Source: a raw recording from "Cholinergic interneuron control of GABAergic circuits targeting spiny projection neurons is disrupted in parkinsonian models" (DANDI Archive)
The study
The authors examine how striatal cholinergic interneurons act on GABAergic interneurons that regulate spiny projection neurons, comparing healthy mice with Parkinson's disease models.

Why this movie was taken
It is one of many repeated trials imaging electrically evoked acetylcholine release in control and model mice; it was not chosen for what it shows. This is a control male C57BL/6 mouse (mouse 3 of its group, slice 2, field 4, trial 3), in a live 280 µm sagittal slice. The striatum is imaged by two-photon at 920 nm with GRAB-ACh3.0, a membrane sensor that brightens when it binds extracellular acetylcholine. Left: fluorescence, fixed contrast. Right: dF/F against the 3 s before the pulse, from -20% (black) to +150% (white). One electrical pulse is logged at 4.95 s, from a bipolar electrode outside the field. The clip runs 0 to 9.042 s in 177 frames, about 0.05 s apart. The field is a 50 µm disc; corners and central dot are unscanned. Frames are smoothed in time over 3 frames and in space, more strongly on the right, so timing and fine detail are blurred; flicker is photon noise. Motion and bleaching are not corrected. Any drug treatment is not given here.

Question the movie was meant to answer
Does the sensor signal change around a single pulse, and if so when, where and for how long?

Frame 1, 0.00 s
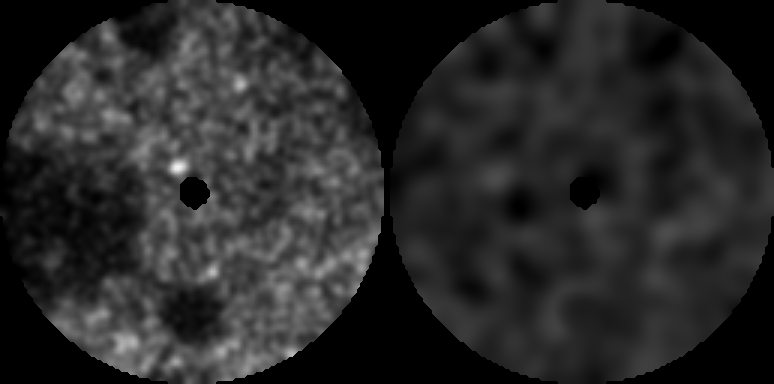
This is a patch of living striatal neuropil, a dense mesh of dendrites, axons and glial processes whose membranes carry GRAB-ACh3.0, so fluorescence reports acetylcholine outside the cells. The sensor fills most of the field but is scarce in a few dark gaps. The smaller one, roughly 8 µm across, is probably a cell body or its nucleus; the largest, nearly 20 µm and cut off by the field edge, could be a large soma, a bundle of myelinated axons or a vessel. The few intense puncta are perhaps sensor aggregates or autofluorescent material.

From other work, striatal acetylcholine comes mainly from sparse cholinergic interneurons, which often fire spontaneously and have hugely branched axons. Acetylcholinesterase rapidly breaks down what they release, and muscarinic autoreceptors restrain further release. The single pulse should excite these axons, directly or through the circuit, testing how much acetylcholine one synchronous volley releases and how quickly it is cleared.

Nearly five seconds before the pulse, no release event is visible. Mean dF/F sits about 6% above the later baseline, shared across the neuropil, with weak patches that look like photon noise and follow no structure. An offset this even at the start of scanning could be sensor not yet bleached or a slightly higher acetylcholine tone; dF/F shows departures from baseline, not absolute concentration.

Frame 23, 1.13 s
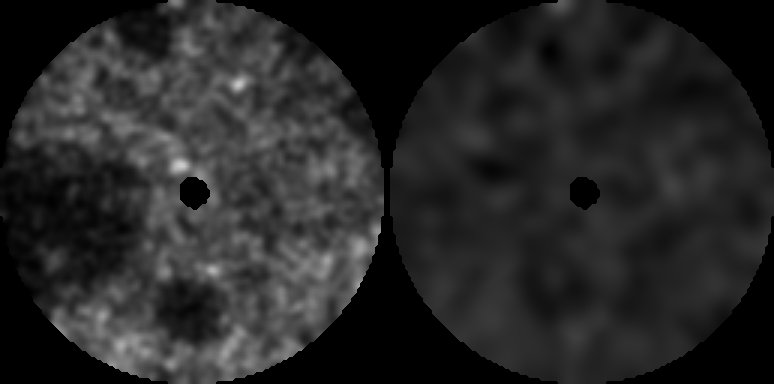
Acetylcholine around these membranes shows no release event through the first second. GRAB-ACh3.0 dF/F only drifts down slowly, from about 6% to about 4% across the neuropil, and the faint patches that appear, including one beside the field centre around 0.6 to 0.8 s, fade again and are no stronger than the flicker elsewhere. A fall this slow and this even, beginning with the scan, is probably sensor bleaching, although a gentle fall in cholinergic tone would look the same. No spontaneous release large enough to stand out is visible.

That does not mean the cholinergic axons are silent. If interneurons are firing here, their scattered, unsynchronised release may be cleared by acetylcholinesterase too quickly or be too small to rise above the noise, and a steady tone would be absorbed into the baseline. The sensor-poor gaps and bright puncta keep their places, so the tissue is holding still and a later change is less likely to come from movement.

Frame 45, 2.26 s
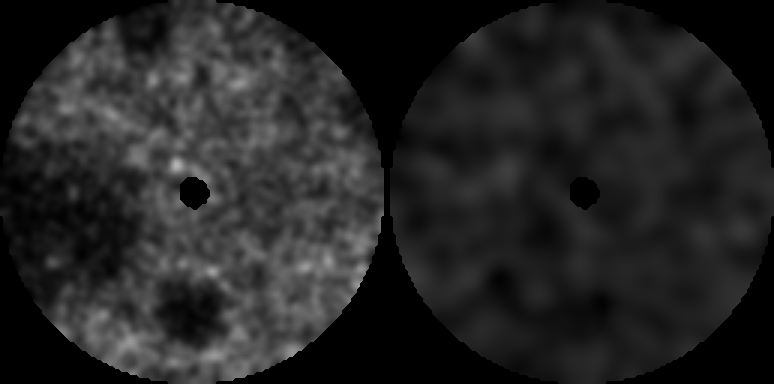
The tissue remains at rest, with no release event: GRAB-ACh3.0 dF/F has weak patches that come and go between frames without growing, spreading or returning to one site.

The baseline window opens at about 1.95 s, so the earlier part of this interval is compared with tissue recorded later. On that scale the neuropil continues its slow shared decline, from about 4% at 1.13 s to about 1% by 2.26 s. The decline is slowing and has no local source, which suits bleaching of the sensor better than a loss of release from particular axons, but a small general fall in cholinergic tone cannot be excluded.

The sensor-poor gaps and the punctum beside the field centre hold their places. Another punctum farther out fades into the surrounding neuropil, but no dF/F change stands out there, so photon noise or a slight focus shift is likelier than a local drop in acetylcholine.

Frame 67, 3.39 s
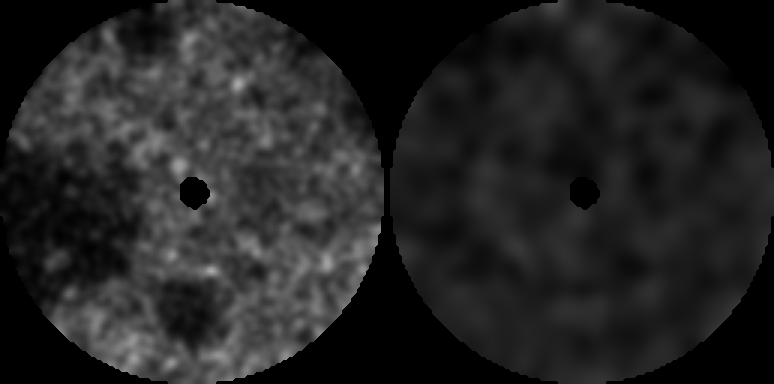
Extracellular acetylcholine still shows no detectable change, with the pulse about 1.5 s away. GRAB-ACh3.0 dF/F stays near zero across the neuropil, and its faint rises and dips are replaced by others within a few frames instead of building up or spreading.

This interval lies wholly inside the baseline window, so an average near zero is partly built in. The more telling point is that no transient stands out within it, so any spontaneous release from cholinergic axons is too small, too brief or too scattered to detect. Some of the deeper dips fall in or beside the large sensor-poor gap, where few photons make the ratio unreliable, so they are poor evidence for local falls in acetylcholine.

The gaps keep their outlines, and a punctum away from the centre stands out again in several frames, which supports noise or slight focus changes as the cause of such flicker.

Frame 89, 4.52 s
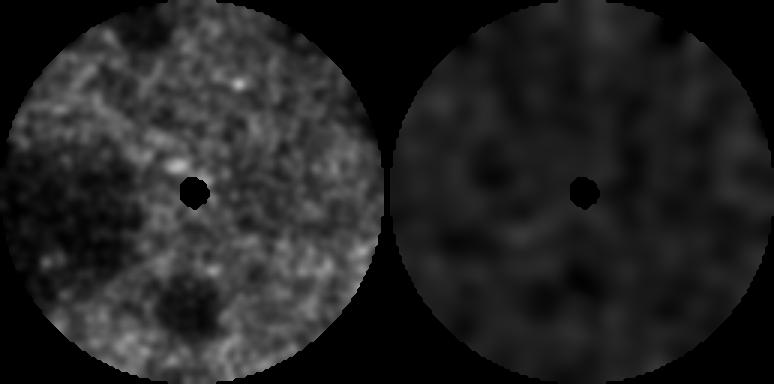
The tissue stays at rest up to about 0.4 s before the pulse, with no detectable build-up or fall in extracellular acetylcholine. GRAB-ACh3.0 dF/F remains near zero across the neuropil. The strongest departure, a small dip at the margin of the large sensor-poor gap at 3.75 s, is gone by 3.96 s, and low photon counts there explain it better than a local loss of transmitter.

The punctum beside the field centre looks brighter and more elongated in some frames, yet dF/F shows no matching rise, so it does not behave like a site of acetylcholine release. The gaps hold their outlines, so the focal plane appears stable.

With no visible spontaneous transient so far, a rise that begins just after 4.95 s, involves much of the neuropil and outlasts a few frames would be hard to attribute to ongoing activity. Cholinergic terminals may still be releasing transmitter below detection.

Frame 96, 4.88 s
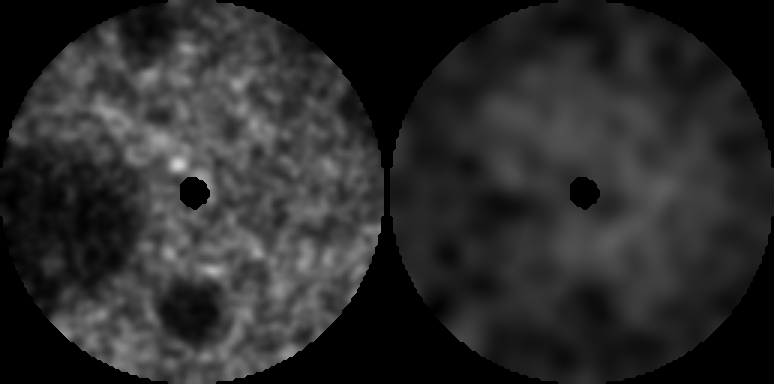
Extracellular acetylcholine stays at rest through 4.83 s, then shows what is probably the leading edge of evoked release. At 4.88 s, GRAB-ACh3.0 dF/F rises together across the neuropil around the field centre, to roughly 20 to 25%, and this is broader and stronger than any earlier flicker. The gaps and the punctum beside the centre hold their places, so movement is an unlikely cause.

The rise is labelled about 0.07 s before the logged pulse, but three-frame smoothing mixes in the next frame, which should span the pulse. It is therefore not evidence of anticipatory release. The cholinergic axons were probably recruited together at 4.95 s, and averaging with two resting frames would dilute the signal.

The outer neuropil and large gap lag, but this need not map release sites: if the disc is scanned in an inward spiral, the centre would be sampled last, after the pulse. The next frames should show whether the outer neuropil joins in.

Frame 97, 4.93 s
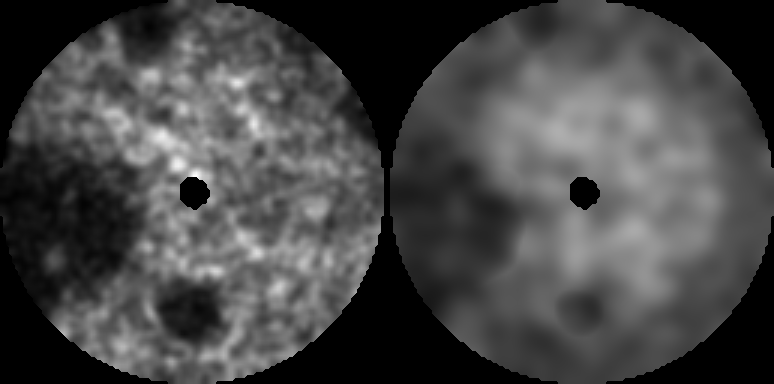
Acetylcholine is now flooding the neuropil as cholinergic axons respond together to the pulse. GRAB-ACh3.0 dF/F climbs within one frame from about 22% to about 70% around the field centre, and the outer neuropil joins in at just under 30%. The rise appears almost everywhere there is sensor at once, with no front crossing from one side. That fits dense, intermingled axons releasing together, with transmitter diffusing short distances between them.

The centre-to-edge step need not be biological: an inward spiral scan would give the centre more post-pulse signal in the three-frame average, so the true onset is probably sharper than this.

The gaps stand out as weaker areas. They hold little membrane sensor and so gain little light, but dF/F is also damped in dim tissue, so they cannot be read as places acetylcholine fails to reach. The bright punctum beside the centre rises proportionally less than its surroundings, gaining about as much light as the neuropil around it on top of its own steady brightness. That favours autofluorescence or unresponsive aggregated sensor over a release site.

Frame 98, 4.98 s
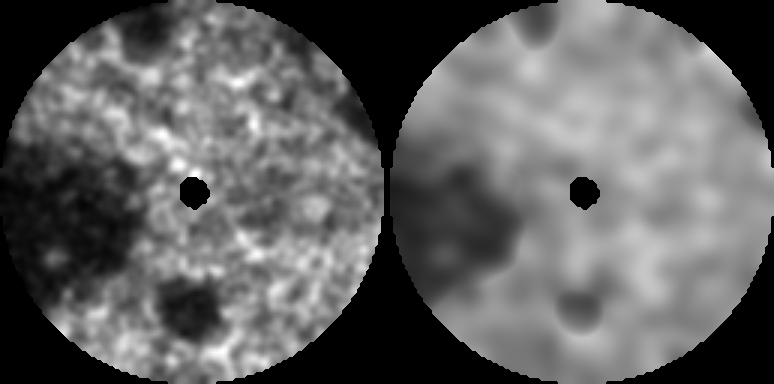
Acetylcholine is now raised throughout the responsive neuropil. The outer tissue has caught up, with GRAB-ACh3.0 dF/F jumping from just under 30% to about 76%, while the central neuropil climbs more slowly, from about 70% to about 88%. This near-collapse of the centre-to-edge step within one frame supports scan order and frame averaging as its main cause, rather than acetylcholine spreading outward from the centre.

The slowing centre suggests that most of the release from this volley is over and that sensor binding is nearing its peak. The response is broad but patchy: one spot in the outer neuropil and another at the rim of the smaller gap reach about 100-110%, against about 80% at the same distance from the centre. The same patches recur in another trial on this tissue, so they are local differences in the tissue and not only noise. Denser release, more responsive sensor or less unresponsive fluorescence could each produce them.

The gaps are now sharply outlined, but partly because dF/F is damped in dim tissue. In the fluorescence itself the large gap brightens by about 40% and the smaller one by about 75%, so acetylcholine is not shown to be excluded; some of that light may be blur from neuropil around them. The punctum beside the centre still lags its surroundings, again arguing against a release site. Clearance by acetylcholinesterase is not yet visible.

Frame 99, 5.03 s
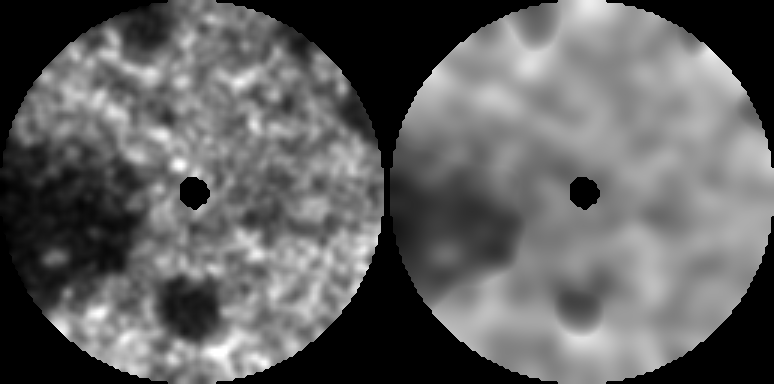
Extracellular acetylcholine is probably past its peak, with clearance now overtaking release. Around the field centre, mean GRAB-ACh3.0 dF/F falls from about 88% to 73%, across most of the neuropil there rather than in one patch. The outer neuropil still climbs, from about 76% to 85%, with its strongest patches near 120%.

This need not mean that acetylcholine is moving outward. The centre rose first and now falls first, as an inward spiral would produce by sampling it later in each frame; the outer neuropil now roughly matches the centre one frame ago. If so, the outer tissue should decline next. Other trials, including one from another control animal, show the same centre-first order, as a fixed scan path would give.

Acetylcholinesterase probably drives the fall, with diffusion diluting what remains, while muscarinic autoreceptors could limit further release. Because the sensor must unbind before it dims, free acetylcholine has probably fallen further than the signal. The gaps keep their outlines, so movement is an unlikely cause.

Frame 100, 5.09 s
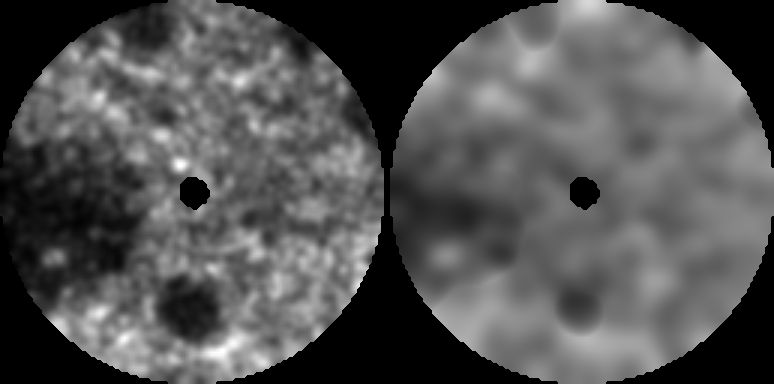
Clearance now dominates throughout the responsive neuropil. As predicted, the outer tissue has joined the decline, with mean GRAB-ACh3.0 dF/F dropping from about 85% to 65%, while the centre falls further, from about 73% to 52%. The outer tissue follows the centre by about one frame on the way down as well as up, which favours scan order over acetylcholine moving outward.

The fall is broad and has no advancing edge, as expected if acetylcholinesterase spread through the neuropil removes transmitter locally, helped by diffusion. Slow unbinding and frame averaging probably make the sensor's decline lag behind free acetylcholine. No second rise is visible, so any continuing release is being outpaced by removal.

A small spot inside the large gap stands out in both fluorescence and dF/F, near 65%. It is brighter than the gap at rest too, so it could be a sensor-bearing process crossing the gap, but photons are few there. The punctum beside the centre stays bright as its surroundings dim, consistent with largely unresponsive material.

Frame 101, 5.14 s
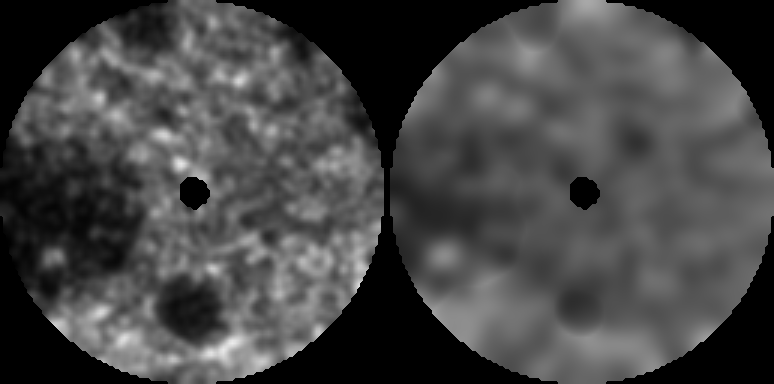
Acetylcholine is still being cleared across the whole responsive neuropil. Mean GRAB-ACh3.0 dF/F falls to about 36% around the centre and 49% farther out, so the outer tissue again sits close to where the centre was one frame earlier. The central signal has dropped by more than half within about 0.15 s of its peak, and its latest step down is somewhat smaller than the one before, as expected if removal slows as less transmitter remains bound. Acetylcholinesterase probably sets much of this pace, but sensor unbinding and averaging also shape it.

The neuropil remains well above rest, so the response is not over. The smaller gap stands out less because its surroundings are dimming toward its own signal, which the dF/F display damps. A small patch between the centre and the outer neuropil has dropped to about 15% while its neighbours hold near 37%; it could mark faster local clearance or weakly responsive membrane, but noise is possible. The spot inside the large gap stays relatively high, supporting a real sensor-bearing process there, though shared frames weaken that evidence.

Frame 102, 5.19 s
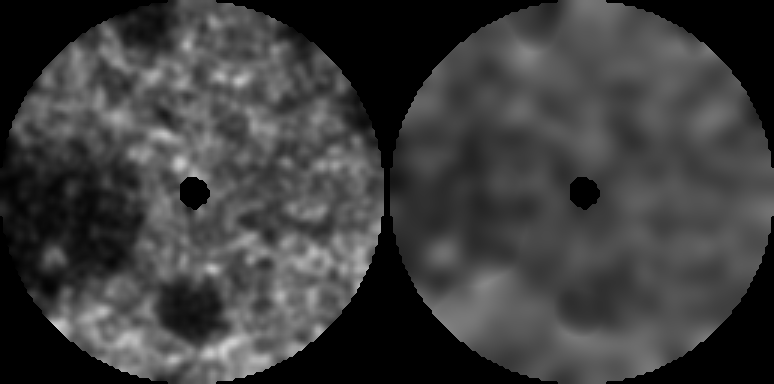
Acetylcholine is still being removed throughout the neuropil, but the sensor signal is now falling more slowly. GRAB-ACh3.0 dF/F drops to about 25-30% around the field centre, a step of about 10 points, and to roughly 30-45% farther out. The centre-to-edge difference is narrowing as both regions approach baseline, which fits a decaying response sampled at slightly different times. The slowing is expected as less sensor remains bound, and its unbinding may now set the pace more than acetylcholinesterase does.

The low patch between centre and outer neuropil stays near 15% while its neighbours fall to about 29%, so it still stands out, though less. It also runs about 10 points low at this stage in another trial on the same tissue, so a slightly faster local decay is possible, but two trials of a small patch are thin evidence. A relatively bright patch in the outer neuropil also fails to match its neighbours of one frame ago; such unevenness is not in itself evidence of renewed release. The spot inside the large gap dims along with the neuropil, as a process bearing working sensor should, although photons there are few.

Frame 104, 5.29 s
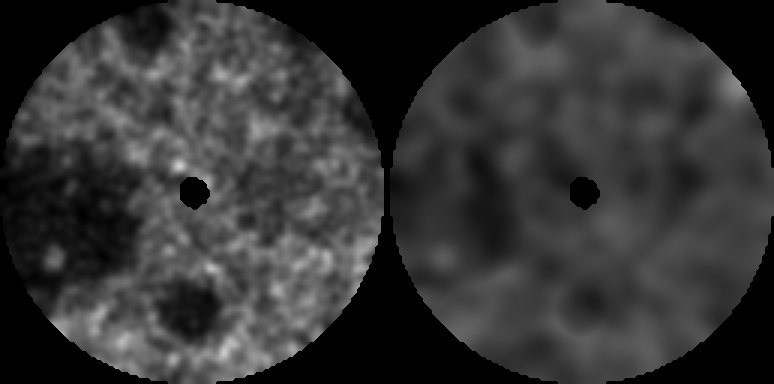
Acetylcholine signalling is now in the slower tail of its decay. Over these 0.1 s, GRAB-ACh3.0 dF/F slips from about 25-30% to roughly 15-25% around the field centre, and to about 20-30% in much of the outer neuropil. Each step is now only several points, against 20 or more soon after the peak. Most of the evoked signal has gone within about 0.35 s of the pulse, but the neuropil remains above rest. Free acetylcholine is probably lower still, with the tail set partly by sensor unbinding; slower removal or weak continuing release could also contribute.

As the shared response shrinks, noise shapes more of the pattern. Scattered patches near baseline lie beside higher ones, and a bright spot appears at the dim field edge, where few photons and edge smoothing make renewed release a poor explanation. The bright patch noted in the outer neuropil at 5.19 s fades. The gaps keep their outlines, so the decline is not due to movement.

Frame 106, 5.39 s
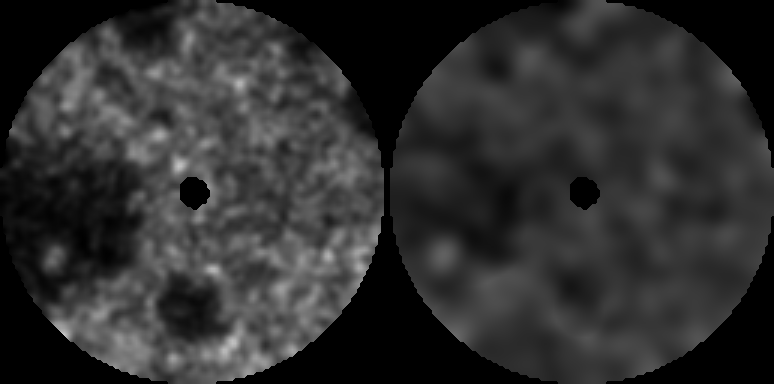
Acetylcholine signalling is settling toward rest, with the slow tail continuing across the neuropil. GRAB-ACh3.0 dF/F eases over 0.1 s to roughly 10-20% in most of the responsive tissue, and the centre-to-edge difference has nearly disappeared, as expected once the signal changes too slowly for scan order to matter. About 0.45 s after the pulse, most of the response is gone but the average still sits about 15% above baseline. Sensor unbinding probably shapes this residue, although a little lingering or newly released acetylcholine cannot be excluded.

No second wave appears. A weak patch beside the centre is no larger than flicker, and the bright spot at the field edge fades, supporting noise there.

The spot inside the large gap no longer follows the neuropil down: it holds near 40%, more than twice the level around the field. Slower local clearance is possible, but photons there are few and in another trial on the same tissue the spot decays with the neuropil, so noise is at least as likely.

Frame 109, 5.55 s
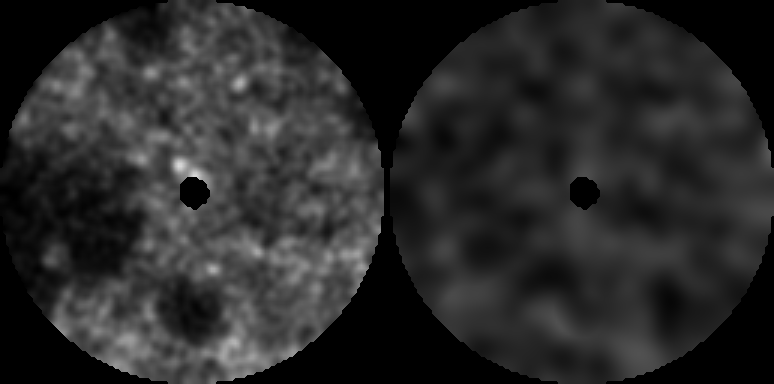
Acetylcholine signalling is now almost back to rest, about 0.6 s after the pulse. GRAB-ACh3.0 dF/F eases from roughly 10-20% to about 0-15% across the neuropil, with the average about 7% above baseline. The remaining change is so slow that neighbouring frames differ mainly by flicker. Removal has therefore outpaced any continuing release, and the small residue could be the last sensor unbinding or a trace of transmitter.

The remaining pattern looks much like resting flicker: a low patch in the outer neuropil and a brighter one beside the smaller gap have no matching structure in the fluorescence, so neither is good evidence for local depletion or renewed release.

The spot inside the large gap falls from about 40% to 20%, still above the neuropil, and remains visible in fluorescence. It is thus probably a sensor-bearing process that is returning to baseline late in this trial, or a noisy one; few photons prevent a firmer choice.

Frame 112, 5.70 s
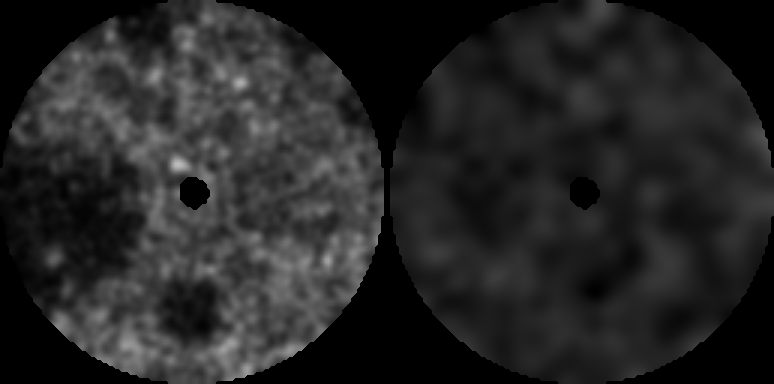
Acetylcholine signalling has nearly returned to rest, about 0.75 s after the pulse. The neuropil average of GRAB-ACh3.0 dF/F slips from about 7% to about 2%, while individual patches scatter on both sides of zero by about as much as they did before the pulse. Because the resting signal was already drifting slightly downward before the pulse, this average probably still stands a few percent above where it would otherwise be. There is no sign that resting acetylcholine is depressed after the volley, though a small pause in tonic release could still be hidden by noise or by the last sensor unbinding.

The brighter patch beside the smaller gap is gone by 5.65 s, so it gives no support for late release. A dip then appears in the neuropil between that gap and the centre, but it is small, has no counterpart in the fluorescence, and shared frames make it look more persistent than it is.

The spot inside the large gap stays between about 20 and 25% until 5.65 s and then eases to about 14%, the last part of the field to settle. Its few photons leave a noisy process as likely as slow local clearance.

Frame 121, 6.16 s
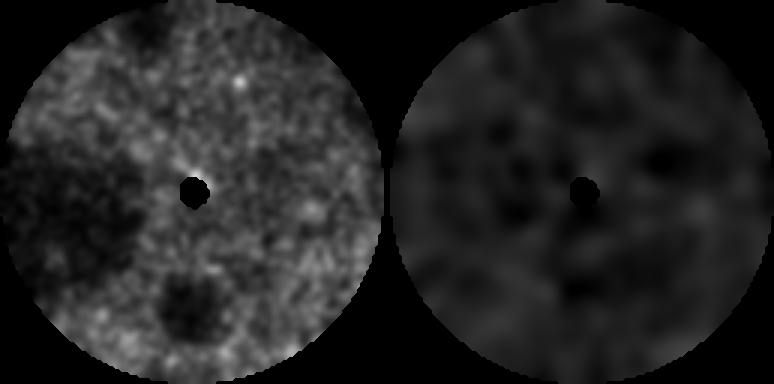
Acetylcholine signalling is back at rest, and about 1.2 s after the pulse there is still no second wave. GRAB-ACh3.0 dF/F loses its last few percent and now scatters around zero across the neuropil, perhaps marginally below it in places. From other work, cholinergic interneurons can pause after a synchronous volley, and autoreceptors can restrain release. However, the dips here are small, change position and include sensor-poor tissue at the large gap's margin, so they are not evidence of a pause. A slight shared dip would also be hard to separate from bleaching.

A punctum near the smaller gap stands out at 5.86-5.96 s and then weakens without a distinct dF/F rise, so it does not behave like late release. By 6.16 s the punctum beside the centre fades while brightness appears nearer the unscanned dot. The gaps and another punctum keep their places, so a small local shift, scan jitter or noise is likelier than acetylcholine moving.

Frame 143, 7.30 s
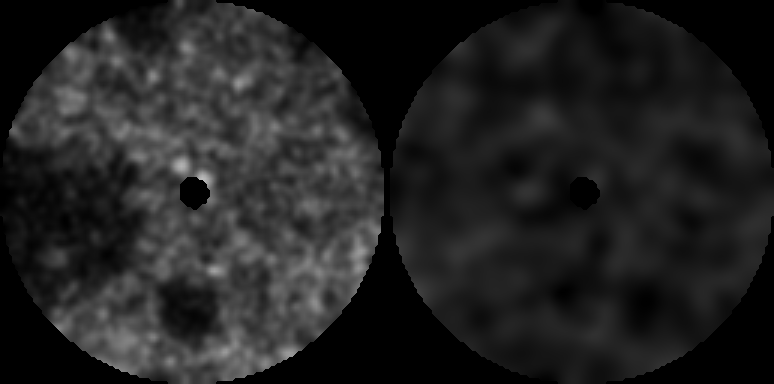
Acetylcholine signalling stays at rest to about 2.35 s after the pulse, so the evoked response remains a single transient that ended within roughly a second. GRAB-ACh3.0 dF/F averages about 2.5% below baseline, with no rebound. This small deficit lies within about a percent of where the slow pre-pulse decline would have carried the signal, so bleaching accounts for most of it and no clear dip in cholinergic tone is needed. Any later change in interneuron firing, such as a pause or rebound, is therefore too small to detect here. Whether the terminals can again release as much is not tested, since no second pulse is given.

The strongest patch, at the outer edge of the neuropil at 7.09 s, is absent at 6.94 and 7.30 s and lies in dim tissue, so noise explains it better than spontaneous release. The punctum beside the centre is back by 6.37 s and then varies in brightness, which supports jitter or noise behind its earlier fading. The gaps keep their outlines.

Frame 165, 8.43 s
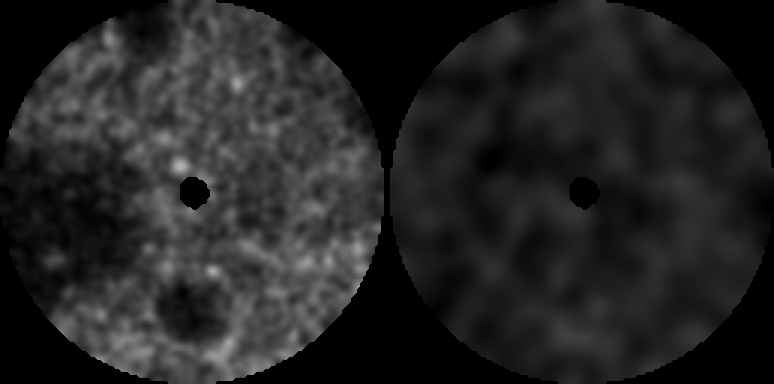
Acetylcholine signalling stays at rest to about 3.4 s after the pulse, with no second wave on the scale of the evoked one and no deepening dip. GRAB-ACh3.0 dF/F averages about 3% below baseline, close to the continuation of the slow decline seen before the pulse, so bleaching explains it at least as well as reduced cholinergic tone.

The small local departures, such as a rise near the centre at 7.65 s, a dip beside it at 7.86 s and a brighter patch at the field edge at 8.22 s, do not persist at the same sites about 0.2 s later. One change is broader: from about 8.3 to 8.43 s the neuropil average climbs by 4 to 5 points, from about -5% to 0%, in most parts of the field. It is several times the usual frame-to-frame scatter but only about a twentieth of the evoked response. It could be weak spontaneous release or a fluctuation in excitation light, and one such event cannot separate them. The gaps and the punctum beside the centre hold their places.

